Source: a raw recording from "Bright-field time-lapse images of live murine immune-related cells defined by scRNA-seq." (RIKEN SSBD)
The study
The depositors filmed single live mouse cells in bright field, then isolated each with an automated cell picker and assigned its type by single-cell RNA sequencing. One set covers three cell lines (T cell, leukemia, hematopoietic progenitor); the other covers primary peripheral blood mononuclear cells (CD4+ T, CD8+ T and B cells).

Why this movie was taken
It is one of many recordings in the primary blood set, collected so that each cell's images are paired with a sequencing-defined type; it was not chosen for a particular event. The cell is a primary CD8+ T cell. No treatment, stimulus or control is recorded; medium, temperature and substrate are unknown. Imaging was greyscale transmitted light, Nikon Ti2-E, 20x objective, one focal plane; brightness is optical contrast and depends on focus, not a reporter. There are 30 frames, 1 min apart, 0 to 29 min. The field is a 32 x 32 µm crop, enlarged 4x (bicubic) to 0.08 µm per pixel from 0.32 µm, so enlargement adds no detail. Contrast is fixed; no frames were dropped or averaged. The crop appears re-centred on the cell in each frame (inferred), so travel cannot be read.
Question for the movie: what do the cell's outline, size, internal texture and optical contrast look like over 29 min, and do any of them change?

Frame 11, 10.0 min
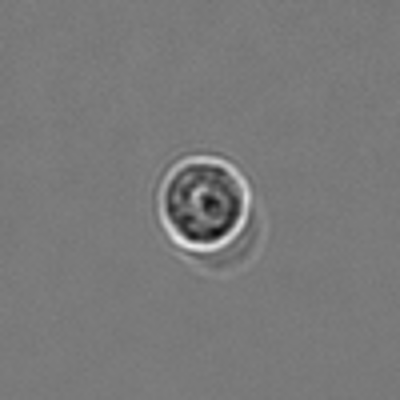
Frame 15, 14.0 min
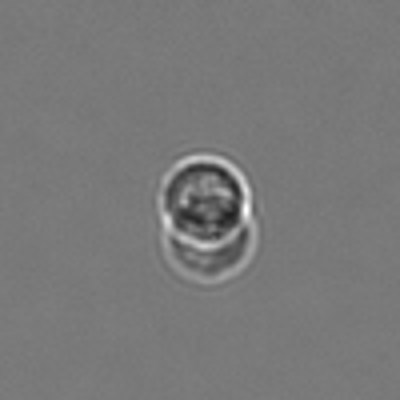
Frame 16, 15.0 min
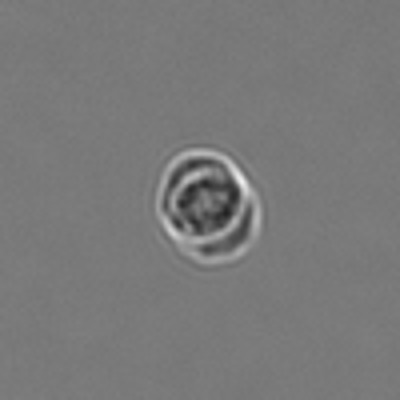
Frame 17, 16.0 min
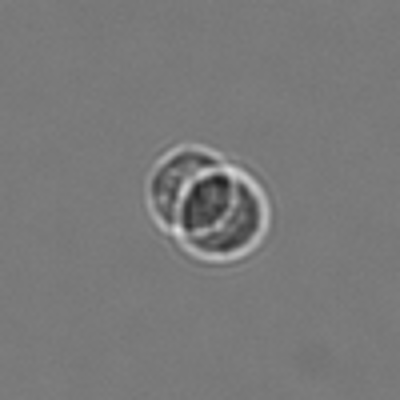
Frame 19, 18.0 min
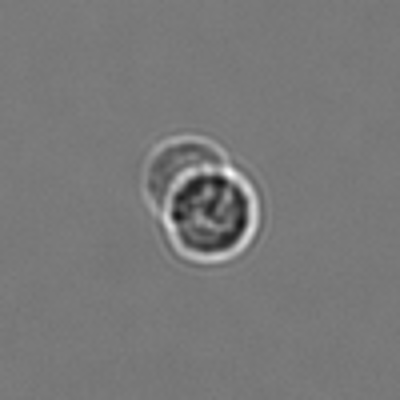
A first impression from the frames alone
A lobe that looks like a bleb or a second cell is probably one T cell recorded twice. Seen: from 10 to 21 min a second disc of cell size, with its own rim and faint mottling, overlaps the body. Its share of the contrast rises steadily while the first outline fades, until a single outline is left at 22 min. The lens-shaped overlap at 16 min is not darker than the single cell was earlier. Inference: a weighted blend of two exposures in a tile overlap explains the cell-sized disc, the shared contrast and the orderly handover better than a bleb, a lamellipodium, division or a partner cell. About twelve of the thirty frames would give false shape and texture values to an image-based cell classifier.

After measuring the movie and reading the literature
Double-outlined T cell is a stitching ghost
A second disc beside a T cell for twelve minutes is very probably the same cell photographed twice and faded together where two camera fields overlap, because the grain of the empty background falls as it does when two exposures are averaged; the raw camera fields were not available to prove it.

The missing test comes first: no raw tiles, capture times or acquisition settings are available, and the record mentions no tiling. The case is therefore made from the processed crops, and processing is exactly what seems to have produced the effect. Cropping and bicubic enlargement alone could not: interpolation gives the wrong noise spectrum.

In 12 of 30 frames (10-21 min) this CD8+ T cell seems to grow a pale lobe of its own size, which becomes the body while the original fades. It could pass for a bleb, division or a partner cell.

What is seen points to a blend. Far from the cell, background grain is constant in frames 1-9, falls to 0.73 at frames 17-18 and recovers. Equal averaging of two independent exposures gives 0.71. The grain has a gradient along y that reverses midway, and a linear cross-fade about 320 px wide beats a uniform weight decisively. Noise and outline weights agree to rms 0.08 over the 10 frames that could be fitted. A weighted blend of two single-cell frames matches frame 17's contrast; a plain sum is twice too strong.

Three of five other movies pair double outlines with reduced grain; one falls to the level expected of a four-tile corner. Two have flat grain and no such double, including one with a persistent lobe.

Several measurements do not help. Once the shared time trend is removed, the two weights correlate only at 0.41 (p=0.23), so their agreement in level, not r=0.97, is the evidence. Two of 12 frames could not be fitted, and faint shares come out too high. Low grain occurs without doubling in main frames 27-30 and in parts of two other movies. Best ramp widths range from 320 to 450 px, and one movie dips below the two-tile noise limit; unequal tiles or a different blending rule may explain this, untested.

That both outlines are one cell is inferred. Why they are displaced is open: the offset is mostly down and right, varies, and does not follow speed across the seam (r=0.04), so cell motion and stage error are not separated.

Blending, duplication and variance loss are known from stitching work (MIST). The first reader's observation holds and its explanation is supported, with about 18 rather than 12 frames blended here. Such frames should be masked before shape or texture is used. How common they are in the whole deposit is unknown: six movies were examined. No new biology is claimed.

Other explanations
Bleb or lamellipodium (about 1%): should not change noise in empty medium; plate4_82's lobe leaves it flat, though that this lobe is a real bleb is itself a visual judgement. Partner cell or division (about 1%): predicts full-contrast bodies and a dark lens, which the unweighted sum shows and frame 17 does not.
Two exposures averaged by another route, such as depositor frame averaging (about 2%): would also halve noise variance, but one uniform weight per frame fails by 822 log units against a spatial ramp. Interpolation or defocus alone (<1%): wrong noise spectrum.
Within blending: constant registration error with a still cell is unlikely because the offset varies frame to frame, but variable stage error is not excluded. Two different cells, one per tile (about 1%): needs each to be absent from the other exposure in all 12 frames.

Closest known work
PMC5504007 (MIST; passages opened), nearest: overlapping microscope tiles joined with linear or non-linear blending; object duplication counted as a stitching error; its reference 12 is titled 'Mosaics of scenes with moving objects'. Differs: the passages read do not describe a live cell doubled by displacement between tiles. PMC13518857 (passages opened): weighted blending lowers variance, toward 50% for uncorrelated tiles; differs: micro-CT sinograms, Gaussian weights, no moving object. PMC4732040 (not opened, abstract): ghosting by moving foregrounds in surveillance video.
Left as new: only its occurrence in this deposit and the use of background noise to flag affected crops; no new biology.

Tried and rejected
Fixed radial templates gave local minima; free profiles still failed in f21-22. First interpolation control had edge errors, redone. Repeated frames: maximum background correlation 0.04. Noise weights outside the y seam (f1-9, 25-30) are not meaningful and were not used. Offset against speed as a test of cell motion: no relation. Common overlap width across movies: not supported; plate3_35 fits 450 px, with 320 px 35 log units worse, and plate5_67 fits 380 px with an uncertain baseline. plate5_74 shows a small steady x gradient (about 0.1) in flat noise, so a gradient alone is not diagnostic. The 15% overlap reading needs an assumed 2048-px sensor and was dropped.

